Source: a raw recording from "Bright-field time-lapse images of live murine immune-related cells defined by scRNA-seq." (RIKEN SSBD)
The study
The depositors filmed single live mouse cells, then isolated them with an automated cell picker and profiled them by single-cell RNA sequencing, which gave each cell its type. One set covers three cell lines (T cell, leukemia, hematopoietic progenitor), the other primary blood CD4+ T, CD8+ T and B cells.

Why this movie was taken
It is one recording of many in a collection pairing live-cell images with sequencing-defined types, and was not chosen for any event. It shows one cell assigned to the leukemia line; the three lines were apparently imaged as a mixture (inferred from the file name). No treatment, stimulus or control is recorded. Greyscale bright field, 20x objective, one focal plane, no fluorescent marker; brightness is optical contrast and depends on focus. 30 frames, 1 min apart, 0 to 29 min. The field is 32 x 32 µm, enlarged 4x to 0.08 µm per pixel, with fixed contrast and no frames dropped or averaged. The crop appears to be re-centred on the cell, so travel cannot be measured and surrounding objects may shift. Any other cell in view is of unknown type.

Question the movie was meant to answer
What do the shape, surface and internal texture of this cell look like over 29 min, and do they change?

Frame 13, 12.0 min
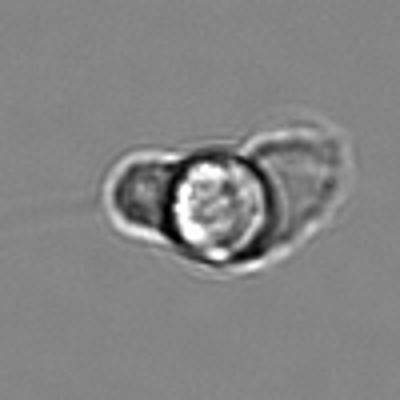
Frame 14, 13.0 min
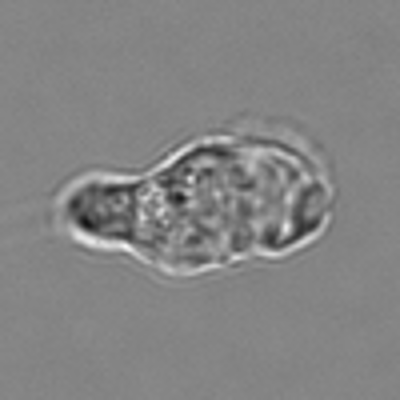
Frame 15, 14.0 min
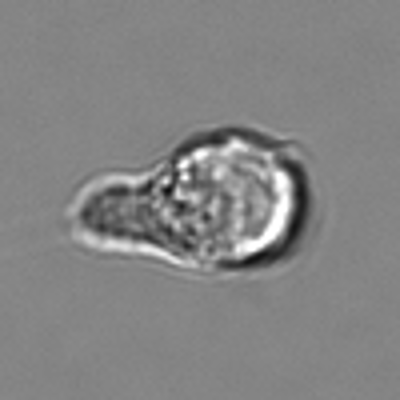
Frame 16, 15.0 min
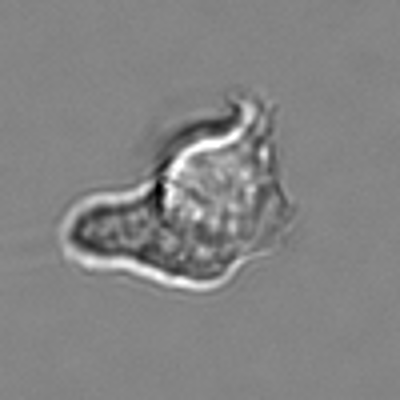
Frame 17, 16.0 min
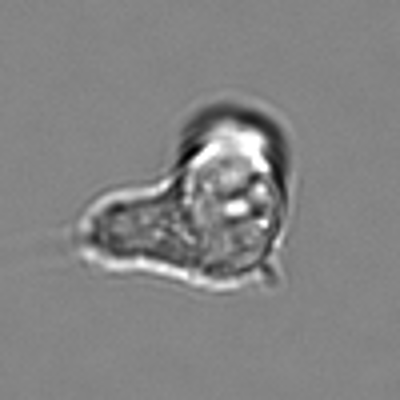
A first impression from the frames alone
Compact, sharply bounded front on even minutes and spread front on odd minutes, possibly an undersampled cortical oscillation. Seen: at 12, 14, 16 and 18 min the front is a strongly refractile ball or dome, and at 13, 15, 17 and 19 min it is flatter or spread. At 20 and 22 min the front again holds a sharply bounded compartment, though less refractile, and at 21 min this is gone. The tail rim changes much less, so a stage-focus artefact is unlikely. Inference: an actomyosin contraction and relaxation cycle. With 1 min sampling, alternation fits a 2 min period but also faster cycles that alias to it, such as 40 s or 24 s. The earlier shuffle test gave about one chance in four for such alternation, and 15 and 17 min still show local refractile edges, so rhythm is a hypothesis.

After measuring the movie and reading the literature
Crawling leukemia cell's front rounds up repeatedly
For about seven minutes the body or front of one crawling mouse leukemia cell repeatedly turned into a bright ball or dome while its tail kept its usual look, but four bright frames taken one minute apart cannot show whether this was a rhythm.

Two tests decide the claim of a rhythm, faster filming and a z-stack, and neither can be run on this archive. What follows concerns one cell and one episode.

The cell crawls with a narrow tail trailing a strand and a broad, busy front. Between 12 and 18 min its body or front becomes strongly refractile: front contrast is 36-38 in four of four even frames, against 15-25 in most frames outside. Background is steady. The tail varies, with a weak rim at 17 min, but does not alternate and never goes dark-rimmed in the seven frames. Whole-field focus or lamp flicker is therefore unlikely.

The first reader's description needs narrowing. Only 13 min is truly low; 15 and 17 min remain bright in part. At 12 min the ball is the cell body behind a flat sheet, at 14 min there is a domed front, at 16 min a tall lobe, at 18 min a ball with a defocused spike. After 19 min the brightness alternation is gone, though faint round boundaries are seen at 20 and 22 min.

The statistics are mixed. In favour of alternation are the chosen window (p=0.02-0.07), the dark-rim fraction (p=0.034, scan 0.053), envelope-keeping scans (p=0.011-0.076) and power near 2 min (51% of detrended power). Against are the whole-movie tests (0.19-0.69), the longest run (0.35), the settings-dependent circle detector (0.002-0.91), and shapes that are no more alike two minutes apart than one. The plain scan (0.13) has little power at a swing of this size, so it does not refute a rhythm.

None of five other movies repeats it, but only one, leukemia 3_16, holds a comparably motile cell.

I infer irregular rounding and re-spreading during amoeboid crawling, about 65% likely, possibly with lifting off the focal plane. Opposite edge contrast at front and tail fits a thicker or differently placed front, but it also occurs outside the episode, and height was not measured. Contraction and its cause are untested.

The nearest paper opened, PMC5614560, shows leukocyte-like pseudopods that last about 60 s and mostly project off the glass; one-minute frames would catch a nearly new front each time. PMC12148041 shows stochastic elongation and rounding in fly fat body cells. The record is silent and no source paper was found. What remains new is one brief case of known behaviour; a true oscillation is about 12% likely.

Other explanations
1) Contraction-relaxation oscillation, 2 min or an alias (about 12%). For: 4 of 4 high frames on even minutes; F and dark-rim tests borderline to nominally significant. Against: fewer than 4 cycles, only 1 clearly low frame, differing forms, brightness alternation gone by 20 min, lag-2 outlines and images no more alike than lag-1.
2) Mainly height or tilt change of a loosely attached front, without rounding by contraction (about 20%). For: local contrast inversion, defocused spike at 18 min. Inseparable from rounding without a z-stack.
3) Whole-field focus or illumination change (about 2%). Against: background steady and tail not alternating; the weak tail rim at 17 min is one frame in which the front is not dark.
4) Separate engulfed or overlying object (about 1%); the nucleus may lie in the round region, untested. Against: appears and vanishes within 1 min and merges with the cell edge at 14 and 16 min.

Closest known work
Nearest: PMC5614560 (opened, passages): HL-60 leukocyte-like cells with free-standing sheets and rosettes lasting about 60 s, mostly out of plane; similar sheets in Jurkat T cells by SEM. Same: minute-scale turnover of an out-of-plane leukocyte front. Differs: 3D fluorescence; no body rounding or fixed rhythm in the passages read.
PMC12148041 (opened, passages): Drosophila fat body cells, stochastic actomyosin waves give repeated elongation or rounding. Same: repeated irregular rounding; differs: organism, cell type, rear waves.
PMC7380942 (opened, passages): Rac1/RhoA oscillation and protrusion-retraction cycles at the front; differs: biosensor and model, MDA-MB-231 context.
PMC3995717 (opened, passages): CLL lymphocytes become amoeboid in culture; no periodic rounding in passages read.
PMC11520405 (opened, passages): intermittent out-of-focus events of motile immune cells in label-free imaging.
PMC3212573, PMC2864235 (abstracts only): pseudopod cycles and expansion/retraction alternation.
Left as new: only this one cell's brief episode; no new kind of behaviour is shown.

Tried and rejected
Unrestricted circle detector: 19-frame 'alternating run' rejected, many late fits sit on the tail halo. Front-restricted detector: depends on settings, run-length p 0.002-0.91. Plain scan test as evidence of no rhythm: rejected for low power at the observed swing. Whole-field flicker: rejected. Search for bright-field contrast inversion returned irrelevant lens papers. Tail mask at 29 min is misplaced and was left out of a check.
Processing: the record lists one fixed contrast, 4x enlargement, re-centring and no dropped or averaged frames; none of these makes a local bright ball on alternate frames. The enlargement softens edges, the crop hides part of the front at 21-24 min, and one focal plane can turn a height change into an apparent ball. The 1-min sampling can alias faster cycles or make irregular change look alternating.

